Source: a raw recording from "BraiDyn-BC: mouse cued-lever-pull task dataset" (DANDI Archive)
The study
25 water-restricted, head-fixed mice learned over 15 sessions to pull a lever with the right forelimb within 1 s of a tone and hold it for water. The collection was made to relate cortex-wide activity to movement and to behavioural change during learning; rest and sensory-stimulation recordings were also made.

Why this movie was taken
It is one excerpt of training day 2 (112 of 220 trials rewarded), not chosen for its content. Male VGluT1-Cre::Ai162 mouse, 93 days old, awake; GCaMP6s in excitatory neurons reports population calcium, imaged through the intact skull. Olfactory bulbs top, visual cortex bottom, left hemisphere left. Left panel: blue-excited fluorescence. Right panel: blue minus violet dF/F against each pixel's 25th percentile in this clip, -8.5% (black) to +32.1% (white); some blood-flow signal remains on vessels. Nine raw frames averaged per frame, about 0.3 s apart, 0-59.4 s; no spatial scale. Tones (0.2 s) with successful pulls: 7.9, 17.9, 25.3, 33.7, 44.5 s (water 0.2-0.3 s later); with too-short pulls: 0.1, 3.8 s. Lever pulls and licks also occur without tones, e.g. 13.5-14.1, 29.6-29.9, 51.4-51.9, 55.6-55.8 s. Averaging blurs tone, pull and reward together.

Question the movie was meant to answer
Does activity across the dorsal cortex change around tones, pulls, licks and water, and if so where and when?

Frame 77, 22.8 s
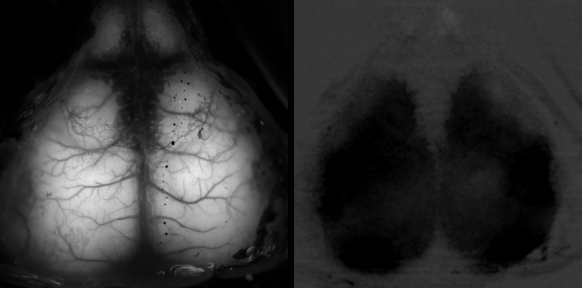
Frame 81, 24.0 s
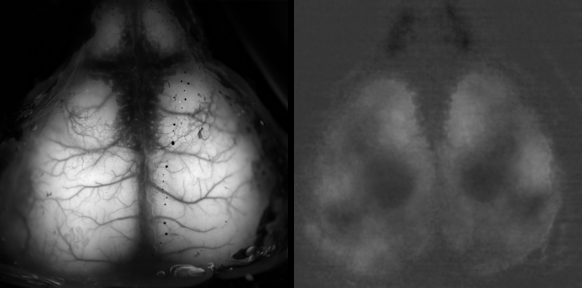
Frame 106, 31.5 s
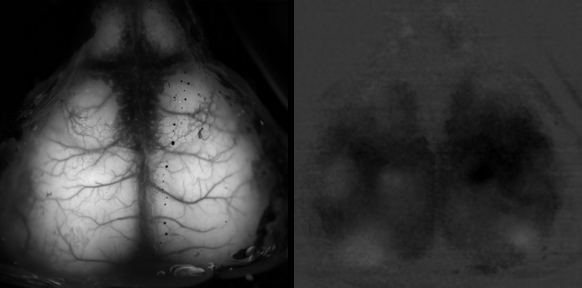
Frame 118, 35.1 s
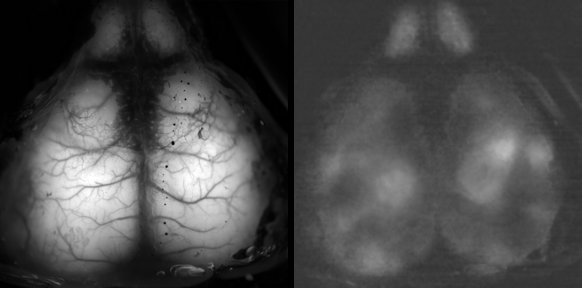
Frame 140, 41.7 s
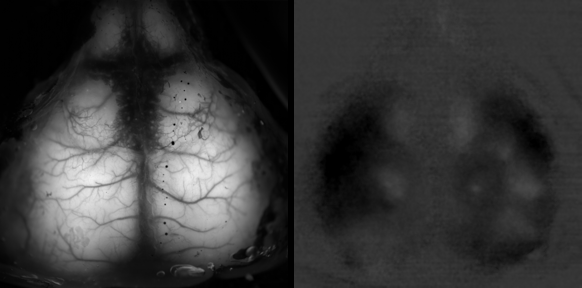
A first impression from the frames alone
A brief frontal burst is usually followed about a second later by a deep low: a possible burst-pause-rebound unit. The notes treat bursts and lows as separate events, but their times pair up. Bursts at 21.6, 40.8, 49.8 and 53.7 s precede lows at 22.8, 41.7, 50.7 and 54.6 s, always 0.9-1.2 s later. A smaller paired burst at 57.3 s precedes the low at 57.9 s. Most of these lows then rebound in medial frontal and lateral somatosensory cortex. The bursts at 11.7 and 28.8 s break the rule: the first fades without a deep low, and the second runs into an untimed pull and licks. Inference: a synchronous discharge could recruit inhibition or after-hyperpolarization and so cause the pause. This could be a normal population event, a twitch followed by quiet, or an epileptiform event with post-event suppression, which has been reported in some GCaMP6 lines [PMC5604087].

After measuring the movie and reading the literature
Brief frontal flashes interrupt low-activity spells
In one minute of one mouse's recording, the front and sides of the cortex flashed six times for about half a second, and activity was already low before at least five of the six, so the dip seen after four of them need not have been caused by the flash.

What could not be tested comes first: no field potential, 30 Hz data or paw video was available, and the order of events rests on six flashes in one minute of one mouse.

The flashes are real. Six times (11.7, 21.6, 28.8, 40.8, 49.8, 53.7 s) the frontal cortex and its lateral border brighten together on both sides, rising 9-21% in one 0.3 s frame and falling to half within one or two, while eight slower peaks take four to ten. Their maps nearly coincide (r 0.86-0.96). They are in the raw blue panel, with little implied violet change and at most 0.04 pixel of motion. The 57.3 s event is too small to count.

The proposed burst-pause-rebound unit is not supported. A low follows four of six flashes, but a low also precedes five of six, and this is the stronger relation: frontal level before the flash is lower than in any time-shifted control, while the level after it is matched by 12% of them. With equal windows and a selection that favours neither side, the result stands (pre p=0.005, post p=0.12), and the low after is clearly deeper than the low before in none of six. Twelve of 17 deep troughs follow no flash; they rebound too. The simplest reading is that the flash interrupts a low, mostly quiet spell and activity then falls back to it.

Several results speak against that reading. The low before is not significant in the other movies (12 events, p=0.11). The lateral border does show a significant low after the flash (p=0.031). In VG105 at rest the level after is lower than before in four of five events, and in the same mouse at rest in three of five. After ordinary troughs activity keeps climbing, whereas after flash-led troughs it is back near zero at 1.5 s (p=0.056). Indicator decay and frame averaging can hide a pause. A pause caused by the flash therefore remains possible at about 25%; across all 18 sharp events the low after the flash has p=0.086.

The nature of the flashes is open. They resemble the interictal-like events of PMC5604087 in size, rate, place and symmetry, but that paper did not test Ai162, and the source paper says its animals show no such activity. A jerk is an equal rival: three of six coincide with very short lever ticks, but three ticks have no flash, and the same mouse at rest flashes with no lever pull recorded.

Decisive test: all sessions of this mouse at 30 Hz, prominence against width, paw video aligned to flash onset, and post-flash level compared with equally deep lows without a flash.

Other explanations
1. The burst causes the pause (inhibition, after-hyperpolarization): about 25%. For: points a-e above. Against: low already there in 5 of 6; post low not significant in the frontal ROI (p=0.12) or in any other movie; all 18 events pooled p=0.086. Mechanism untested.
2. Flashes are interictal-like GCaMP-line events (about 35%, compatible with either account of the low). For: 9.5-18.8% peaks, 6 in 59.4 s (0.1 Hz), bilateral antero-lateral, stereotyped. Against: the source paper says none; true width not resolvable; some ordinary rises share the map (r 0.81-0.90 at 13.5, 33.6, 42.9 s); Ai162 is not in the published table; width and amplitude form a continuum in VG105.
3. Twitch or movement (about 35% as nature of the flashes). For: very brief lever ticks (21.7, 28.8, 40.6 s) fall at 3 of 6 flashes (circular p=0.003, chosen post hoc; all lever onsets p=0.07). Against: 3 of 6 flashes have no tick, 3 of 6 ticks have no flash, and the same-mouse rest flashes occur with no lever pull recorded. Needs video.
4. Projection, averaging or excerpting. Motion, blood flow and display do not make the flashes (<3%). Nine-frame averaging widens and lowers them, blurs tick-versus-flash order and may mask a pause. A one-minute excerpt with six events could by itself give the apparent pairing. Black clipping reaches 10.8% of right-panel pixels and slightly understates lows.
5. Selection of pairs: explains much of the stated rule (p=0.026 for the five chosen, 0.12 for all six).

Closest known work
Nearest: PMC5604087 (opened). Same: brief, >10% dF/F, bilateral antero-lateral, stereotyped events at about 0.1-0.5 Hz with 0.5-1 s refractory spacing. Differs: no Ai162 in its table (Slc17a7-Cre;Ai95 0/7; Slc17a7;Camk2a;Ai93 1/5); it reports no obvious behavioural signs, while 3 of 6 here fall at lever ticks; a fluorescence low after events was not found in the passages read, so the first reader's 'post-event suppression' is not borne out there. Left as new: only the description of flash-like events in one Ai162 mouse and a low before them in one clip.
PMC12307678 (opened in passages): same animals, says such events are absent.
PMC5550430 (opened in passages): drug-induced focal interictal events in visual cortex; not spontaneous or frontal.
PMC6331430, PMC5582872 (not opened, search openings only): awake cortical states, up-down transitions.

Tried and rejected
Motion, blood flow, display clipping as source of the flashes: rejected. Regular rhythm: no clear periodic peak in the autocorrelation. Low after the flash beyond shifted controls: not significant in the frontal ROI for all six or in the other movies; significant in the lateral ROI (p=0.031). Rebound as burst-specific: rejected. Low before the flash as a general rule: not established outside the main clip. Lever ticks as full explanation: 3 of 6 only. Map alone as a marker of an abnormal event: rejected, ordinary rises reach r=0.90. Corrected from my first draft: the deepest frontal trough is 40.2 s, before a flash, not 31.8 s; 12 of 17 troughs follow no burst, not nine.

